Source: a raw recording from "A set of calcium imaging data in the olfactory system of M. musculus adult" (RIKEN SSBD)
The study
In vivo two-photon GCaMP imaging in adult mice of olfactory sensory neurons, their terminals in glomeruli, and mitral/tufted cells. The collection was made to compare activity under different nasal airflows and during odors at several dilutions.

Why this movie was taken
It is one trial of many, with periodic airflow (one artificial sniff per 0.6 s, inferred) and benzaldehyde 1:10000 (inferred from the label). A matching condition uses continuous airflow. The signal is from mitral/tufted cells, probably dendrites in glomeruli (inferred); GCaMP variant and genotype are not recorded. Both panels show the same 509 x 24 µm strip. Top, gray: fluorescence. Bottom: dF/F against the mean of 41-46 s; black no change, red +30%, yellow +80%, white +150% or more, blue -25%, cyan -50%. There are 188 frames, 0.106 s apart, each the mean of 3 scans, covering 41.0-60.8 s of a 315 s recording. Odor onset, first of six, is put at about 48 s from signal timing in sampled trials; no stimulus or breathing trace exists. Blurring, and no motion or bleaching correction, limit small or slow changes.

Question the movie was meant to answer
Does fluorescence change along the strip with periodic airflow and around the inferred odor time, and if so where, when and in which direction?

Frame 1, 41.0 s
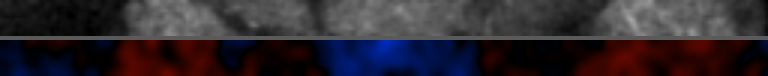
Mitral and tufted cells, the output neurons of the olfactory bulb, are filmed here before the inferred odor onset. Each usually sends one primary dendrite into a single glomerulus, where axons of sensory neurons sharing one odorant receptor release glutamate onto its tuft. Depolarization admits calcium, which GCaMP reports, while periglomerular and other interneurons restrain the output. Known work also shows that airflow alone can drive sensory neurons, partly through mechanosensitivity, so tufts can follow sniffing without odor. The trial asks how these glomeruli behave under rhythmic airflow and then when dilute benzaldehyde probably arrives.

The strip crosses several bright territories about 50-100 µm wide, separated by darker gaps, as expected for dendritic tufts packed into neighbouring glomeruli; fine streaks in one end territory are probably dendrites. The glomeruli are not in the same state: calcium sits modestly above its 41-46 s mean in the outer bright territories but below it across the broad central one. Because each territory deviates largely as a unit, the difference probably reflects glomerulus-specific input, perhaps different phases of response to the artificial sniff. One frame cannot separate that from spontaneous fluctuation or slight tissue movement, nor show inhibition.

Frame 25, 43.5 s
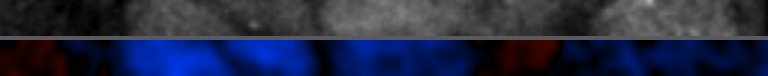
The tufts are cycling through brief calcium rises well before the inferred odor time, with a beat of about 0.6 s, as expected if each artificial sniff excites their sensory inputs. The small glomerulus between the first and central ones keeps the steadiest time: averaged over its tuft, calcium swings from about 15% below the mean to 15-20% above on every cycle. In the matching continuous-airflow trial this strip loses the rhythm, so the pulses of airflow are its likely source; mechanosensitive sensory neurons could supply it (PMC13116878).

The first bright glomerulus, beside the dim end, is stronger but erratic. It reaches nearly 30% above the mean at 41.4-41.5 s, hardly responds to the sniff at 42.0 s, climbs to about 35% at 42.7 s and is low again at 43.5 s. Its outline stays put while the whole tuft brightens, so sideways movement is an unlikely cause.

The central glomerulus rises with the small one, reaching about 16% on most cycles. The far-end glomerulus follows roughly 0.1 s later and gains up to about 12%. Different input timing or local inhibition could set this order.

The quick falls probably reflect calcium clearance between input bursts, perhaps sharpened by periglomerular inhibition. Values below the mean are troughs of this rhythm, not proof of suppression.

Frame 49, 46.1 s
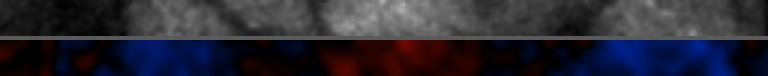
The glomeruli keep cycling every 0.6 s with no sustained rise before the inferred odor time, so rhythmic airflow probably still drives the tufts. The small glomerulus peaks first, at 15-19% above its mean near 43.8, 44.4, 45.0 and 45.6 s, with the central one close beside it. The far-end glomerulus follows each peak by about 0.1 s, reaching 8-11%, and is among the last to fall. Sensory axons reaching threshold later in the sniff, or local inhibition, could delay it.

The first glomerulus is again the least regular: it stays just below its mean through the sniff at 45.0 s, then reaches 20% at the next. Because it can miss a sniff while its neighbour responds fully, the rhythm is unlikely to be mainly one shared movement. At 46.1 s the central tuft is already slightly raised on the next rise, while the first and far-end ones are still below their means.

The dim territory before the far end shifts by about 3% in the opposite direction, perhaps through a different phase, inhibition or a little out-of-plane motion. A far-end dendrite brightens and fades together with its tuft, about 0.05 s behind it, so calcium in that one cell may explain its comings and goings as well as focus does.

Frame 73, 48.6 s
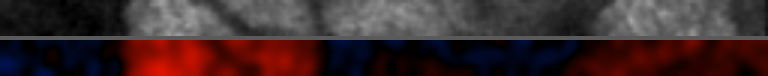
The tufts are still cycling with the probable sniff rhythm as the inferred odor onset near 48 s passes, and no clear benzaldehyde response has emerged. Each sniff lifts the small and central glomeruli together, the first glomerulus with them or slightly later, and the far-end one about 0.1 s behind. Thus the far-end tuft is the most elevated at 46.9 and 47.0 s because its neighbours are already falling from the same burst, and at 48.2 s it is simply the last to decline. Delayed sensory input or slower local inhibition could produce this repeated lag.

The size of the rise changes independently in each glomerulus. The first reaches 25% at 46.3 s, the central about 20% and the far-end 17% on the following sniff, while the small one holds at 15-17%. Troughs sit 15-20% below the mean in the first and small tufts and 5-13% below in the others.

At 48.6 s the first glomerulus is about 20% above its mean and the small one 15%, while the central one stays near its own. These peaks are within the pre-odor range, so airflow alone could explain them.

The dim territory again moves weakly opposite its neighbours.

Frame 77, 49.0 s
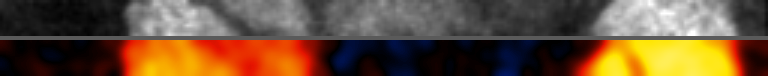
The first strong, selective response appears, probably as benzaldehyde reaches the epithelium on one artificial sniff. Between 48.6 and 48.9 s the tufts complete an ordinary decline to near or below their mean, the small glomerulus again falling first. By 49.0 s, about 0.1 s later, calcium in the far-end glomerulus is nearly 90% above its mean, with the first near 60% and the small one near 40%. The central and dim territories barely change.

All three responding glomeruli exceed their earlier airflow peaks, and the far-end one, among the weakest under airflow alone, now outranks the first, so a stronger sniff alone is a poor explanation. The same three glomeruli respond at nearly the same time in the matching continuous-airflow trial, supporting odor drive. Odor-activated sensory axons probably release glutamate together, and external tufted cells may amplify the burst. Whole tufts brighten within fixed outlines, arguing against movement. The central glomerulus may lack matching receptors or be inhibited; it normally rises together with the small one, so delay is a weak explanation.

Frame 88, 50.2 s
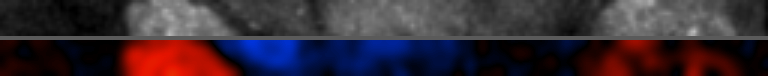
The odor response, probably to benzaldehyde, comes as two bursts about 0.6 s apart. Calcium averaged over each tuft peaks at 49.2-49.3 s, at roughly 125% above the mean in the first glomerulus and 135% in the far-end one, and again around 49.8 s. The first glomerulus nearly regains its peak, but the far-end one reaches only about 90%, perhaps through sensory adaptation or presynaptic inhibition of its axons. Two similar bursts, with the same selective weakening, appear in the matching continuous-airflow trial, so pulsed odor delivery rather than the sniff alone could set the interval.

At 49.5 s these two tufts stay well above the mean, so the bursts ride on carried-over calcium or sustained input. The small glomerulus falls to about 10% between peaks of about 60% and 45%. The first and small glomeruli climb by 49.7 s while the far-end one rises a frame later, keeping the lag it showed under airflow alone.

The central glomerulus gains less than 10% at both peaks and dips to about 10% below its mean between them, making a delayed strong response less likely. By 50.2 s the first is still about 25% up and the far-end near 10%, while the small and central tufts are below their means. Clearance plus local inhibition could explain this, but one trough does not show that the response has ended.

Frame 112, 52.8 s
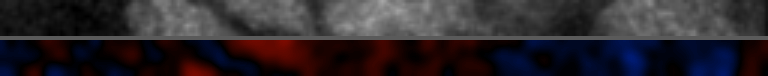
The strong odor response, probably to benzaldehyde, ends, and the glomeruli recover unequally. Two that responded, the small and the far-end, settle below their pre-odor means: averaged over whole cycles they sit about 14% and 9% low from 50.4 to 51.6 s, and are still about 8-9% low in the next second. The same two sag by about 7% in the matching continuous-airflow trial, which has no rhythmic focus change, so this is probably a real after-effect rather than ordinary troughs. Adapted sensory axons, presynaptic inhibition or afterhyperpolarization could each cause it. In other experiments suppressed mitral/tufted calcium usually accompanies suppressed glutamate input (PMC8059884).

The small tuft's sniff rhythm also shrinks, its swing falling from about 30 points to 10 near 50.4 s before regrowing to 24 by 52.2 s; the next sniff lifts it to about 8% above the mean at 52.8 s.

The first glomerulus gives a third, weaker burst of nearly 40% at 50.3 s, when the far-end one is near its mean, then returns to airflow-sized rises of 10-20%. The central glomerulus jumps briefly to about 28% at 51.0 s, perhaps on release from lateral inhibition, a stronger airflow burst or spontaneous firing. The far-end dendrite lights up by about 35% at 50.5 s while its tuft is low; calcium may outlast the tuft's in that one cell, since it also falls later in the control trial.

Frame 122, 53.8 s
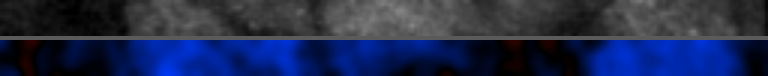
The tufts are back to following the probable sniff rhythm after the odor response, with airflow input probably alternating with clearance and local inhibition. The small and central glomeruli peak first, near 52.8 s, and the first follows, reaching about 22% above its mean at 53.0 s when the other two have already slipped below theirs. All fall by 53.2 s, the small one deepest at about 20% below. On the next sniff the small and central glomeruli reach about 10% and the first about 16% at 53.4 s; the far-end tuft, last as before the odor, is just above its mean at 53.5 s.

By 53.8 s all four bright tufts are low, at roughly 9-17% below. The dim territory stays near its mean, arguing against a uniform loss of signal. Aligned pauses in sensory input or shared inhibition could explain this.

The small and far-end glomeruli now have nearly full swings, but both their peaks and their averages, about 7% below the pre-odor mean, remain lower than before. Their sniff-driven input has therefore probably recovered faster than their resting calcium.

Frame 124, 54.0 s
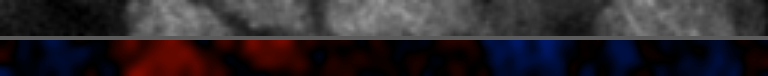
The tufts come out of their shared pause one after another within about 0.2 s, so the glomeruli probably receive the next airflow burst, or are released from local inhibition, at different times. The small glomerulus moves first: by 53.9 s its calcium has gone from about 15% below its mean to 7% above, while the first glomerulus next to it is still about 7% below. The first reaches about 10% above at 54.0 s as the small one holds. This staggering across one sharp border argues against a field-wide brightness change.

The central and far-end glomeruli only return to about their means. The far-end one is slowest, climbing from about 17% below, in keeping with the lag it showed before the odor, so the odor has not reset this order. Its dendrite brightens again as the tuft recovers, which its own calcium could explain as well as focus. The dim territory slips about 6% below its mean, again opposite its neighbours. These rises stay within the airflow range and give no sign of a renewed odor response.

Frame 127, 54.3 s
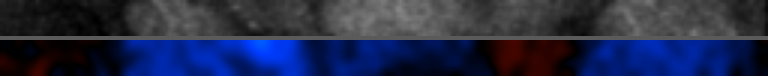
The tufts finish one brief airflow-linked cycle and sink into another shared trough, the small glomerulus leading the fall. By 54.1 s its calcium is already slightly below its mean, while the first and central ones are still about 8% above. Those two decline together over the next 0.1 s, the first to about 5% below and the central to its mean. At 54.3 s all four bright tufts are low, the small one deepest at about 20% below, the first 15%, the far-end 13% and the central 8%. This comes about 0.6 s after the previous trough. Staggered sensory input followed by local inhibition could produce the sequence.

The small tuft takes about 0.3 s to fall from 7% above its mean to 20% below, losing 6-11 points per 0.1 s. Calcium clearance and GCaMP decay could accommodate that without inhibition or movement being required. The dim territory rises about 6% as its neighbours dim; a small airflow-linked depth shift remains possible, but the different timing of neighbouring tufts argues against it as the main cause.

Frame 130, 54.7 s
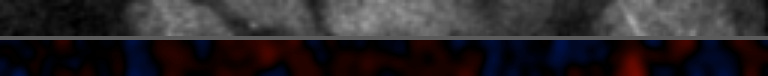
The tufts recover from the shared trough in the same order as one cycle earlier, so the stagger probably reflects a repeating difference in when each glomerulus gets airflow-driven input or escapes local inhibition. The small glomerulus again moves first: its calcium climbs from the deepest low to about 10% above the mean by 54.6 s, while the first glomerulus is still about 9% below. At 54.7 s the first only regains its mean as the small one already wanes. The small tuft's rises come 0.6 s apart, matching the inferred sniff interval.

The central glomerulus gains only to about its mean, and the far-end one is again late, returning to its mean at 54.7 s. There the signal above the mean is concentrated along the dendrite, which reaches about 15%. That dendrite tends to follow its tuft by about 0.05 s, so calcium in one cell that is recruited late is a reasonable reading, although a focus shift cannot be excluded. This is one of the weakest sniffs since the odor, and nothing exceeds the airflow range.

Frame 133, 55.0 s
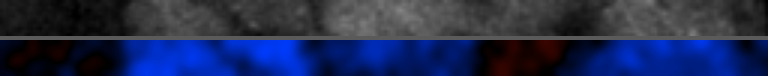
The tufts sink together into another trough, and the first glomerulus now falls as low as its neighbour, so airflow-driven input has probably lapsed while calcium clears, perhaps helped by local inhibition. The small glomerulus again turns first, slipping about 7% below its mean at 54.8 s while the central one is still near its own. By 55.0 s the first and small tufts are about 20% below, the far-end one 15% and the central one 11%.

This fall takes about 0.3 s, like the one before it, a pace that calcium clearance and GCaMP decay could explain. It also follows a weak rise, so the low is not simply rebound from a strong burst; weaker ongoing input or inhibition are possible causes.

The far-end dendrite fades as its tuft dims and the dim territory rises about 4%. Averaged over the last two cycles, the small and far-end tufts still sit 6-7% below their pre-odor means, so a mild after-effect of the odor probably persists beneath the rhythm.

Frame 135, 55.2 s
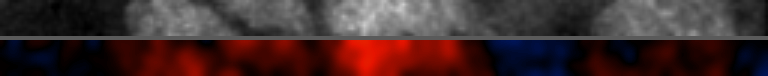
The tufts climb out of the trough on the next probable airflow burst, but the central glomerulus now responds most strongly. Its calcium goes from about 11% below the mean to 6% above by 55.1 s, then to about 20% above at 55.2 s, with parts of the tuft near 30%. The small glomerulus rises in step with it, reaching its mean at 55.1 s and about 9% above at 55.2 s. The first, still about 10% below at 55.1 s, catches up to 11% above, so it keeps its delay behind the small one. The far-end tuft is again slow, ending barely above its mean.

The central tuft's size, rather than its timing, is what changes. It may receive stronger sensory input on this sniff, be released from lateral inhibition or add a spontaneous burst; it made a similar jump at 51.0 s. In the matching continuous-airflow trial it jumps alone by nearly 30% before any odor, so release after odor is not needed to explain this. The peak comes about 0.6 s after the small tuft's last one, fitting airflow rather than renewed odor. The dim territory dips by about 4% as its neighbours rise.

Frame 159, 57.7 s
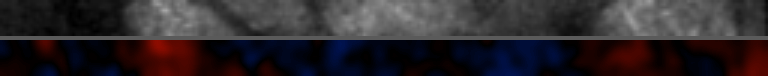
The tufts keep following the probable sniff rhythm without a renewed odor response, but the central glomerulus stands out again. After all four bright tufts fall by 55.6 s, its calcium surges to about 30% above the mean at 55.8 s, its largest rise so far, while the first and small glomeruli gain only 7-9% and the far-end about 12%. The surge is gone within about 0.2 s. Coming one sniff after the previous jump, it could be stronger sensory input, release from inhibition or a spontaneous burst joining the sniff.

The next sniffs are more ordinary. The small glomerulus reaches 13% at 56.4 s, followed by about 9% in the first and 6% in the far-end, with the central barely raised. At 57.0 s the first, small and central tufts all reach about 10%, and the far-end peaks 0.1 s later at 5%. Each sniff thus draws a different balance of excitation and inhibition from each glomerulus, while the order is roughly kept.

All four are low again at 57.3 s, the small one deepest at 18% below; by 57.7 s the first is about 9% and the far-end 3% above, while the small one is already falling. A fixed spot beside the small glomerulus shows in the troughs mainly because the tuft around it darkens, so it is only weak evidence for a focus shift.

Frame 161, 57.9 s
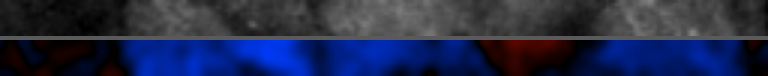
The tufts fall together into another trough about 0.6 s after the last, as expected if airflow-driven input lapses between sniffs and calcium clears, perhaps with help from local inhibition. The small glomerulus, already slightly below its mean, leads the fall, reaching about 13% below at 57.8 s and 19% below at 57.9 s. The first glomerulus drops from about 9% above to 5% below within 0.1 s, then to 15% below. The central and far-end tufts end about 12% low. In the far-end tuft the dendrite stays slightly above its mean at 57.8 s while its surroundings dim, consistent with calcium that peaks and falls a little later in that cell.

The spot beside the small glomerulus stands out again as that tuft dims, but it does not itself brighten. The dim territory rises about 5% only at 57.9 s, so it could be responding in a different phase as well as shifting slightly in depth. Nothing here suggests renewed odor drive.

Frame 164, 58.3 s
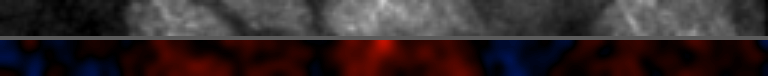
The tufts climb out of the trough on what is probably the next airflow burst, with the central glomerulus joining early and the far-end one last, as on most sniffs. By 58.0 s calcium in the central tuft is almost back to its mean and the small one has recovered from its deep low to about 8% below, while the first and far-end tufts remain 7-9% below. By 58.2 s the first, small and central glomeruli are about 10% above, but the far-end one is only near its mean and reaches about 3% at 58.3 s, as the small one already wanes. Staggered sensory input or release from local inhibition could set this order.

The central rise peaks near 24% around a branching, dendrite-like streak, well above the 10% average of its tuft. Calcium concentrated in the dendrites of a few cells is possible, as is a slight focus shift. The dim territory falls about 3% below its mean. The rises remain within the airflow range.

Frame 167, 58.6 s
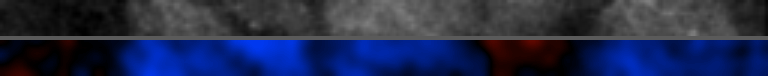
The tufts sink into another shared trough, about 0.6 s after the low at 57.9 s, so airflow-driven input has probably lapsed again while calcium clears, perhaps helped by local inhibition. The small glomerulus falls first: at 58.4 s its calcium is about 6% below the mean, while the first still holds 5% above and the central and far-end ones are near theirs. By 58.5 s all four are low, and by 58.6 s the small one is 18% below, the first 16% and the central and far-end about 12%. The small tuft's lead thus holds in falling as well as in rising.

The central tuft's streak loses its rise over about 0.2 s, from roughly 16% above the mean at 58.3 s to 10% below at 58.5 s, a pace that does not demand movement. The spot beside the small glomerulus and the dim territory's 4-5% rise are both clear by 58.5 s, so a small depth shift remains possible. Yet the far-end dendrite remains visible then although its tuft is already low, fading only at 58.6 s, as expected if its calcium simply lags.

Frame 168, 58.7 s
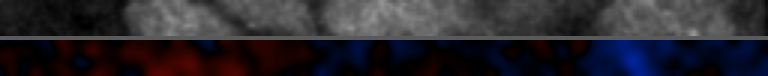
The tufts begin recovering from the trough, probably on the next airflow burst, with the far-end glomerulus again lagging. Within about 0.1 s calcium in the first glomerulus goes from about 16% below its mean to 6% above, and in the small one from 18% below to slightly above. The central tuft only returns to about its mean, while the far-end one stays about 5% below, lowest in a band along its dendrite. Later sensory input or longer-lasting local inhibition could delay that glomerulus, and the cell owning the dendrite most of all.

The first tuft recovers alongside the small one here and ends higher, so the small one's lead in rising does not hold on every sniff, or is too short for this sampling.

The spot beside the small glomerulus fades into its brightening tuft, and the dim territory loses its 4% rise. A uniform depth shift would not easily leave the far-end tuft behind. The rises remain within the airflow range.

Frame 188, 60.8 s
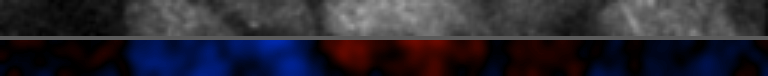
The tufts keep cycling at the 0.6 s beat to the end of the movie with no renewed odor response, each glomerulus scaling its rise independently. The first leads in size at 58.8 and 59.4 s, at 15-20% above its mean. The central glomerulus then surges on its own to about 26% at 60.0 s, peaking while the first and small ones reach only 10%, and rises most again at 60.7 s, to about 16%. Stronger sensory input, release from inhibition or a spontaneous burst could explain these jumps, which resemble its earlier ones.

The far-end glomerulus, low at 58.7 s, reaches about 6% at 58.9 s and is back near its mean by 59.0 s while the small and central ones have already fallen, supporting its delay. Its dendrite brightens later still, staying more than 20% up at 60.2 s as the rest of the tuft declines.

At 60.5 s the small and central glomeruli are about 4-5% above their means while the first is 13% below and then peaks only at its mean. By 60.8 s the first and small are 8-10% low but the central tuft remains about 6% above. Over these last cycles the small and far-end tufts average only 2-5% below their pre-odor means, so their post-odor sag has largely faded.

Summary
Mitral and tufted cells carry the olfactory bulb's output. Sensory axons sharing one receptor excite their dendritic tufts within a glomerulus, while local interneurons restrain them; GCaMP reports the resulting calcium. From 41.0 to 48.9 s, four bright territories, probably glomeruli, cycle every 0.60 s, mostly within 20% of the mean, with the first reaching 35%. The small and central ones rise together, the first about 0.05 s later and the far-end about 0.08 s later. Airflow-driven sensory input probably sets this rhythm, which is missing under continuous airflow. At 49.0 s the far-end and first glomeruli rise abruptly, peaking near 135% and 125% at 49.2-49.3 s, with a second burst near 49.8 s. The small glomerulus reaches about 60% and the central one less than 10%. Benzaldehyde is the likely cause. Afterwards the small and far-end tufts sag about 10% below their pre-odor means for roughly 3 s while the small one's sniff rhythm shrinks and regrows. Cycling in the same overall order continues to 60.8 s, with solitary surges in the central glomerulus.

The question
Yes. Fluorescence rises and falls throughout, including before the odor, in all four bright glomeruli, by about 9-17% either side of the mean. The matching continuous-airflow trial shows at most about 2% at this period, so periodic airflow is the likely cause. A small airflow-linked depth shift may contribute, since the dim territory moves oppositely by about 3%; it cannot be the main cause, because tufts differ in timing and vary independently in size. The odor-time change is clear: increases from 49.0 to 50.0 s, largest in the far-end and first glomeruli, moderate in the small one and slight in the central one. The same glomeruli respond in the control, supporting benzaldehyde, although no stimulus trace exists. Troughs at 54.3 and 57.9 s belong to the rhythm. The cycle-averaged decrease after 50.2 s in the small and far-end tufts recurs in the control, about 7% below, and is probably odor-evoked.

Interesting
1. The far-end glomerulus weakens from about 135% to 90% between bursts, while the first nearly regains its peak. The control repeats this, so confidence is fairly high for two trials. It also has two bursts, so odor pulses may set their interval. Sensory adaptation or presynaptic inhibition may differ between glomeruli; the mechanism is a guess. Image sensory terminals and block GABA-B receptors.

2. The far-end glomerulus trails the small one by about 0.08 s both before and after the odor, so a fixed difference in input timing or inhibition is likely. Confidence is high for the delay, low for its cause. Faster imaging of sensory axons and tufts with an airflow trace would test it.

3. The central glomerulus barely joins the odor bursts, yet surges to 20-30% at 51.0, 55.2, 55.8 and 60.0 s. Release from lateral inhibition is possible, but it surges by nearly 30% before any odor in the control, so spontaneous activity may suffice. Compare blank trials, then silence periglomerular or short-axon cells.

